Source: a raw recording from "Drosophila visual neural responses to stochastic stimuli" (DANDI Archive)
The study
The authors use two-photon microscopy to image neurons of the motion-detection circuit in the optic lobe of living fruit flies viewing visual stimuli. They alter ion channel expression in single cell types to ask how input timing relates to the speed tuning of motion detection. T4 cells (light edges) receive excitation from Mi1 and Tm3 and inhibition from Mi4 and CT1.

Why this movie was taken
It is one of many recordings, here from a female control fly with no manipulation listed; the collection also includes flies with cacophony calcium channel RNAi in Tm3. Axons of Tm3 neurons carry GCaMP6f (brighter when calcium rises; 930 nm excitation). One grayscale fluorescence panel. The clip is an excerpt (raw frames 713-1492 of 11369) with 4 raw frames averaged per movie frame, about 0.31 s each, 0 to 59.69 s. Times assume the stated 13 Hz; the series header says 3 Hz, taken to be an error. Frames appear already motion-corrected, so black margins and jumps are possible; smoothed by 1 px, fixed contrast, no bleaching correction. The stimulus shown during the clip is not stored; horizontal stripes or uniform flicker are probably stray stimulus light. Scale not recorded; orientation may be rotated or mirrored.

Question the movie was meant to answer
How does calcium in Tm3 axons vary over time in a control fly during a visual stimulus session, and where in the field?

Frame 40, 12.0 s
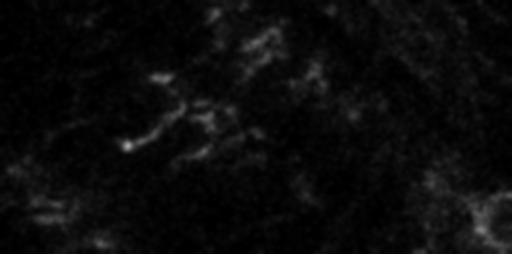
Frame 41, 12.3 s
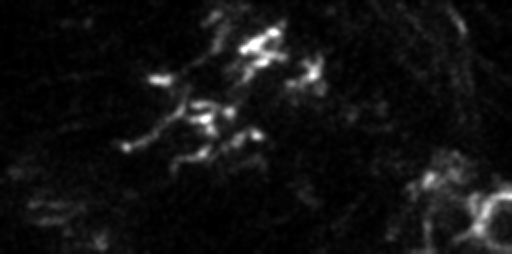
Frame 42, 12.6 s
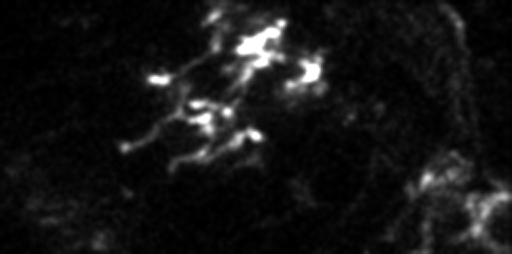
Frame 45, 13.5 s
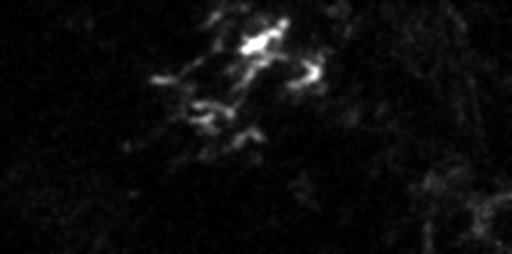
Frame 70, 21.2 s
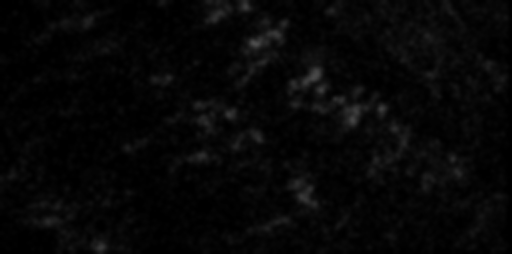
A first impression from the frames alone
The strongest central bursts always come with a right-edge flare; weaker bouts lack one. Seen: the central clusters reach the display limit in four bursts (from 12.3, 22.2, 30.2 and 41.8 s). Each time the distant right-edge neurites flare within about 0.3 to 0.6 s, before or after the centre. Central peaks below the limit at 9.8-10.5, 40.3, 47.7, 49.2, 56.9 and 58.5 s bring little or no ring response. The first bout is a partial exception: the right edge flares at 2.5-3.4 s after a sub-limit central peak. Inference: two separated groups that switch together between strong and weak modes may share a high-contrast stimulus event, or a gain state such as arousal or octopamine, which is known to alter responses of T4 input neurons. Because the order varies, a fixed chain from one group to the other is unlikely.

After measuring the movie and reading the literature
Fly visual terminals flare in stimulus-driven order
In one fly, two distant groups of visual nerve endings flared close together in four strong bursts but in changing order, during a roughly 10-second activity cycle that five control flies shared, which fits a common visual programme better than an internal state.

The test that would decide cause, alignment to the stimulus log, cannot be run, and neither walking nor the rest of the raw recording is available. What follows separates what is seen from what is inferred.

Seen, in one fly: 4 of 4 display-limit central bursts have a right-edge flare within 0.62 s. The ring leads in three and follows in one, and these signs survive 200 changes of box and threshold. This part of the first reader's account stands. The 'strong and weak mode' part does not. The largest of five flares came with a fading, below-limit centre. Two supposed weak peaks belong to the same bouts as strong bursts. Amplitudes are inconclusive: r is -0.56 over five flares but +0.53 without the first. Coincidence tighter than shared bout timing is also unproven, since 4 of 24 shuffles match as well.

Across movies, all six have a cycle near 10 s, although the main movie's own Fourier period is 9.45 s. Five of five control flies share its phase on session time (p = 0.0045; the four others without this fly, p = 0.017). Spontaneous arousal in separate animals would not stay in step, so a common visual programme is the natural inference. The single RNAi fly is 3.1 s out of phase, in a longer file; that is unexplained, and with it p is 0.037.

Within bouts, onset maps show regions switching on in varying order, as expected if Tm3 terminals, which report light onset (background knowledge), view different places and features arrive from different sides. In three of four bursts the neighbouring terminals R2, R3 and B reach only 8-36 % of their maxima. In the fourth, R2 and B are at their maximum and R3 at 42 %, so a flash or a gain change there is possible. Arousal triggered by the stimulus is not excluded. Large bout-to-bout changes in most or half of clusters occur in this movie and 2 of 5 others, not in the remaining three.

Processing: four raw frames are averaged to 0.31 s, so the -0.19 and +0.32 s lags are near one frame and rest on interpolation; -0.49 and -0.66 s are firmer. Averaging cannot create flares in separate places. Clipping hides true central peaks. A single optical section could miss other terminals, and axial movement is unmeasured. The 60-s excerpt limits the count to seven bouts, one cut off.

The nearest opened paper shows local ON responses at Mi1 terminals; shared gain is known in optic glomeruli. The source paper could not be opened. What remains is an ordinary, probably stimulus-driven pattern, with the identity of the ring untested.

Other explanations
1. Gain state (arousal or octopamine): about 8 % as main cause. For: 4 of 4 bursts have both groups strong; at 42.2 s nearly all boxes rise together. Against: R2, R3 and B are low in 3 of 4 bursts, the largest flare has a weak centre, and cycle phase is shared by 5 control flies. Not excluded: arousal set off by the stimulus, or modest gain on top of it; no behaviour was recorded in the file.
2. Full-field flashes or flicker without spatial structure: about 15 % for the strong bursts. For: 42.2 s burst near-simultaneous outside the ring; the RNAi fly nearly synchronous. Against: robust lags of -0.66 to +0.32 s and sign change. Different response delays in the two groups could give a fixed lag, not a changing sign under one flash type.
3. Ring and stripe (r = 0.96) as a separate set of axons or another labelled cell type with its own tuning: about 40 % as an addition, compatible with stimulus drive; identity untested.
4. Body movement or focus shift: about 4 %. In-plane shift is small and decay is indicator-like; axial movement was not measurable.
5. Fixed chain between groups: about 1 %; sign reverses in 1 of 4.

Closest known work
Nearest opened: PMC13211874 (passages). Mi1, another T4 input, imaged at axon terminals: calcium rises to light onset, localised receptive fields from bar noise; moving edges used to select ROIs at the start of T4/T5 recordings. Same: local ON responses in T4 inputs. Different: Mi1, another laboratory, known stimuli, no distant pairs. Left as new: only the description of this pair in one Tm3 fly, which is not a new principle.
PMC9651947 (passages): a shared gain factor across optic glomeruli, weakly and negatively correlated with walking. Same question of shared gain; different cells, with stimuli and walking recorded. It shows that shared gain occurs in the fly visual system, so gain cannot be dismissed a priori.
PMC6797552 (passages): Tm axons run through the chiasm to the lobula; anatomy only, relevant to the stripe.
PMC4443275 and PMC3411070 (abstracts only): octopamine changes motion-sensitive neurons; not Tm3.

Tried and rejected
Amplitude link: r = 0.70 (7 bouts), -0.56 (5 flares), +0.53 without the first flare; inconclusive, so my earlier use of -0.56 as evidence against gain is withdrawn. The earlier statement that R2, R3 and B stay low in central bursts is narrowed to 3 of 4. The earlier phase p of 0.012 used a coarser period grid in the null; redone on one grid it is 0.0045. Pairing beyond bout timing: 4 of 24 shuffles as good, not established. Repeated frames, in-plane drift: not the cause. The ring half-rise at 38.9 s (E5a) is noise-level and unused. Boxes were hand-drawn; the bout at 0 s is cut off, so its central onset is unknown. Searches for Tm3 imaging and T4-input state modulation gave no direct match.

